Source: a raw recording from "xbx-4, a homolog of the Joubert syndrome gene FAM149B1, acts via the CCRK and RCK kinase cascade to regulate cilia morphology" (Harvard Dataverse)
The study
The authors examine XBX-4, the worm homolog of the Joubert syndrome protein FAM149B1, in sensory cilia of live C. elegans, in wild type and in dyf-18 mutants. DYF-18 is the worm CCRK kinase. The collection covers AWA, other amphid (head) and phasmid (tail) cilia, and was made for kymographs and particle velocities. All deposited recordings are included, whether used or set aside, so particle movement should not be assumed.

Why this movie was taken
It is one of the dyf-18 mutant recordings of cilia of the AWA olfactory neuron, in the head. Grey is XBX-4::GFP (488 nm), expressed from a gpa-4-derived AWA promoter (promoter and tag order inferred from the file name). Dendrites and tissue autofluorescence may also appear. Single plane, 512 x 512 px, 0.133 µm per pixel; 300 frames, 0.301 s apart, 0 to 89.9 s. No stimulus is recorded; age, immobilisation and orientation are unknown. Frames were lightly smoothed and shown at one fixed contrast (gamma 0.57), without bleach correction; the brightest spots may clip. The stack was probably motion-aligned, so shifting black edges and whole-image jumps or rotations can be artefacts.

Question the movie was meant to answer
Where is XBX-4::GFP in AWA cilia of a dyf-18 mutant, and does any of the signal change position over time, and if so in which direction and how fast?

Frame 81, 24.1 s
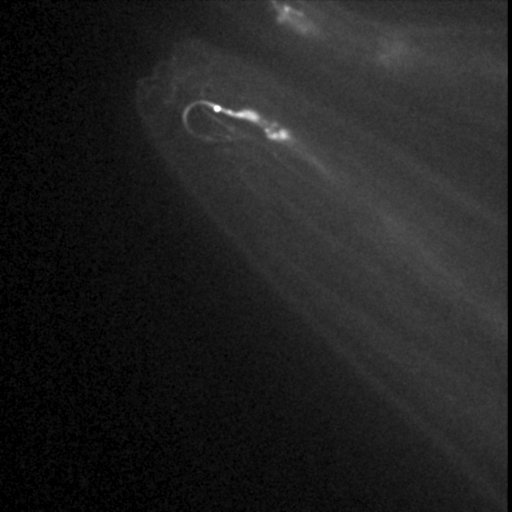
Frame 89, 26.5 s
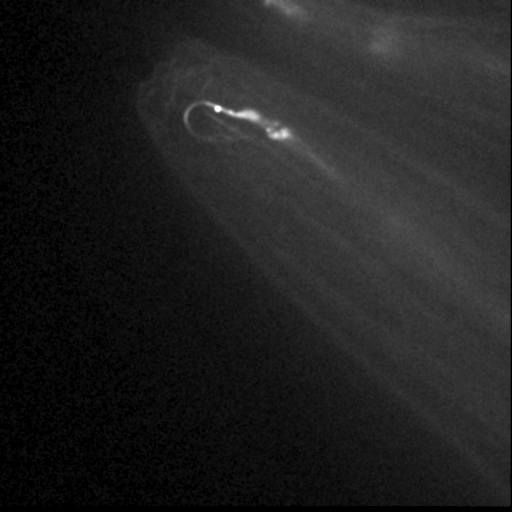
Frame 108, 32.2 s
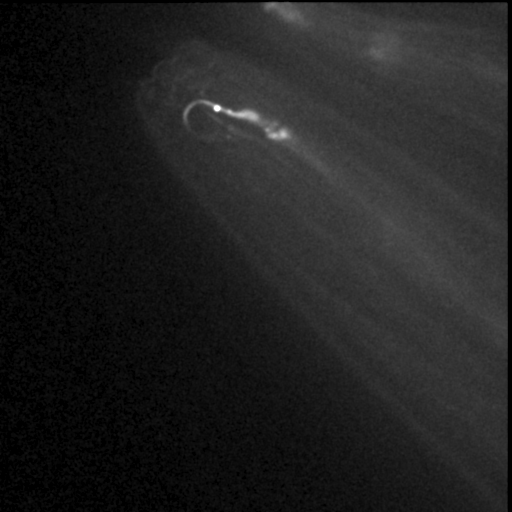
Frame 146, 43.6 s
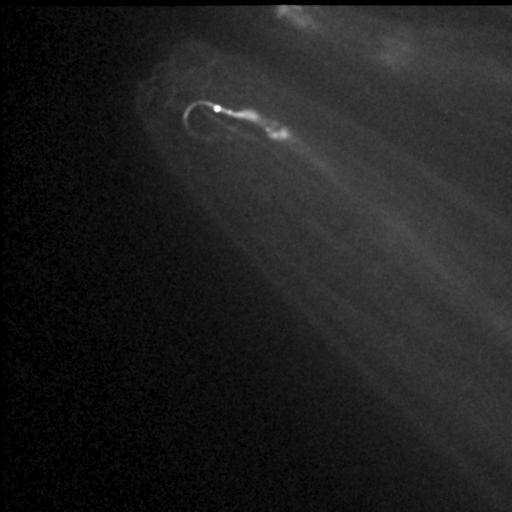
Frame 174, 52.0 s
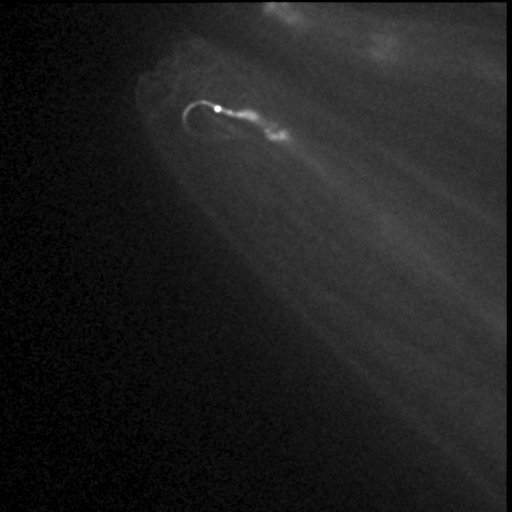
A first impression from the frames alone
XBX-4 trains start slowly and speed up at nearly the same place on the filament. The notes measure train after train leaving the bead at about 0.2 to 0.4 µm/s over the first 2 µm. Most then reach 0.5 to 0.8 µm/s on the loop (30.4 to 33 s, 62 to 66 s, 77 to 81 s, 84 to 88 s). The contrast is only a few per cent, so the contact sheets alone cannot show it. A speed change tied to a place points to a local property of the cilium. In other C. elegans cilia a similar gain marks exit from the transition zone and a hand-over from kinesin-II to OSM-3. Here it happens in an unusual, curled AWA cilium without DYF-18, and it may sit 9 µm or more beyond the first large pool. Whether loss of DYF-18 lengthens the slow stretch is unknown, because no matched wild type gave tracks.

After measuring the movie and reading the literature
Ciliary cargo speeds up along curled dyf-18 cilia
In one worm lacking the kinase DYF-18, patches of the cilium protein XBX-4 move outward along a curled smell-neuron cilium and about double their speed within five micrometres; two of three other mutant movies also show speeding up, but at other distances, so no fixed switch point is shown.

Three needed tests could not be run: matched wild-type tracks, a 3D path, and imaging of motors or a transition-zone marker. The test of a shared switch point came out against the claim. What remains is acceleration.

In this dyf-18 AWA cilium, XBX-4::GFP packets move outward from the bead region along a curled filament. They travel at 0.32 µm/s (0.29-0.34) between 0.7 and 2.4 µm past the bead and 0.62 µm/s (0.51-0.77) between 2.8 and 5.0 µm. Five train fits exceed the mirrored control; four of the five accelerate and one does not, and independent fits in the two stretches agree. An accelerating model improves the line score 1.20-fold, which 0 of 72 simulated constant-speed movies reached. Against this, the two-window ratio alone was not specific in a noisier simulation, and weaker trains cannot be told from the control.

The four breaks lie at 2.1-2.9 µm, but a smooth gain fits almost as well as a step (0.214 against 0.218), and a second strand meets the arc nearby. The reading of a local property at one place is therefore not shown.

Projection could mimic the effect: a steeply tilted filament appears slower and brighter. Width stays at 0.50-0.56 µm where speed changes, which makes this unlikely without excluding it. Display smoothing, gamma and clipping affect the bead but not the analysed stretch; whole-filament flicker inflates distal speed and had to be removed.

Two of three other dyf-18 movies accelerate. Movie 020 ramps from 0.48 to 1.66 µm/s, nearly doubling where width is steady. Movie 014 goes from 0.91 to 1.70 µm/s and then levels; most of its gain lies where width varies, so foreshortening stays open there. Movie 016 is nearly flat, 0.61 to 0.70. None shares the main movie's position. Two wild-type movies gave no tracks, so nothing is attributed to DYF-18.

The nearest paper opened, PMC11043347, shows trains accelerating in phasmid cilia as OSM-3 gradually replaces kinesin-II. That mechanism is inferred here, not seen. The source paper could not be read; its record says AWA kymographs and velocities exist. I call this a new case of a known behaviour. The part worth following is the long ramp to about 1.7 µm/s in AWA, seen in focus in one movie.

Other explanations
1) Foreshortening (about 15% as main cause here). A twofold effect needs about 60 degrees of tilt and 3.5-4 µm of depth over 2 µm. Width stays 0.50-0.56 µm at s 0.6-5.8 and rises to 0.69 out of focus. In 020 speed nearly doubles from s 9.5-11.5 to 13-18 at width 0.50-0.56. In 014 it is not excluded: the acceleration lies mostly at s 0.6-6, where width is 0.59-0.77, and speed is level where width is steady. No z-stack exists.
2) Flicker, jitter or analysis bias (under 5% as the cause). Flicker does inflate speeds, but acceleration survives correction and simulation.
3) A second strand meeting the arc near s 2.0-2.5 sharpening or moving the apparent break: plausible, untested.
4) Transition-zone exit at this point (about 10%): no marker; the slow stretch reaches at least 2.4 µm past the bead, and moving signal is already present before it. The phasmid transition zone spans about 0.3-1.0 µm.
5) Lengthening of the slow stretch by loss of DYF-18: cannot be assessed.

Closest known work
PMC11043347 (passages opened), nearest: in phasmid PHA/PHB cilia, kinesin-II speed rises from about 0.1 to 0.35 µm/s across the transition zone and substantially more after about 1 µm; trains accelerate as OSM-3 gradually replaces kinesin-II. Same: gradual acceleration and similar first speeds. Left as new: XBX-4 as the reporter, AWA, a dyf-18 background, and a longer ramp.
PMC11593760 (passages opened): AWA IFT only in the proximal stalk, from line segments; no position profile in the passages read.
PMC9391949 (passages opened): AWA cilia lack clearly demarcated middle and distal segments; dyf-18(ok200) studied for shape.
PMC12158429 (passages opened): OSM-3 regional regulation; proposes DYF-5 and DYF-18 may restrain it at the tip.
PMC3555962 (not opened; search text): OSM-3 alone is faster in distal segments. PMC12020746: not available.

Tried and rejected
Sharp step as preferred model: not demonstrated. Earlier count "five of six trains": corrected to 4 of 5, because the sixth scores below the mirrored control. Uncorrected speeds, including 2.2 µm/s in 014: flicker-inflated. Two-window speed ratio as sole evidence: not specific under heavy noise. First injection control: failed, its mirrored background dominated. Bead as origin: not supported. Wild-type 076 (two strands) and 072: incoherent lags; 072 has only 84 frames and a disturbance near 13 s.
Not run, impossible here: matched wild-type tracks, 3D path, motor or transition-zone markers, tests on raw unclipped data.

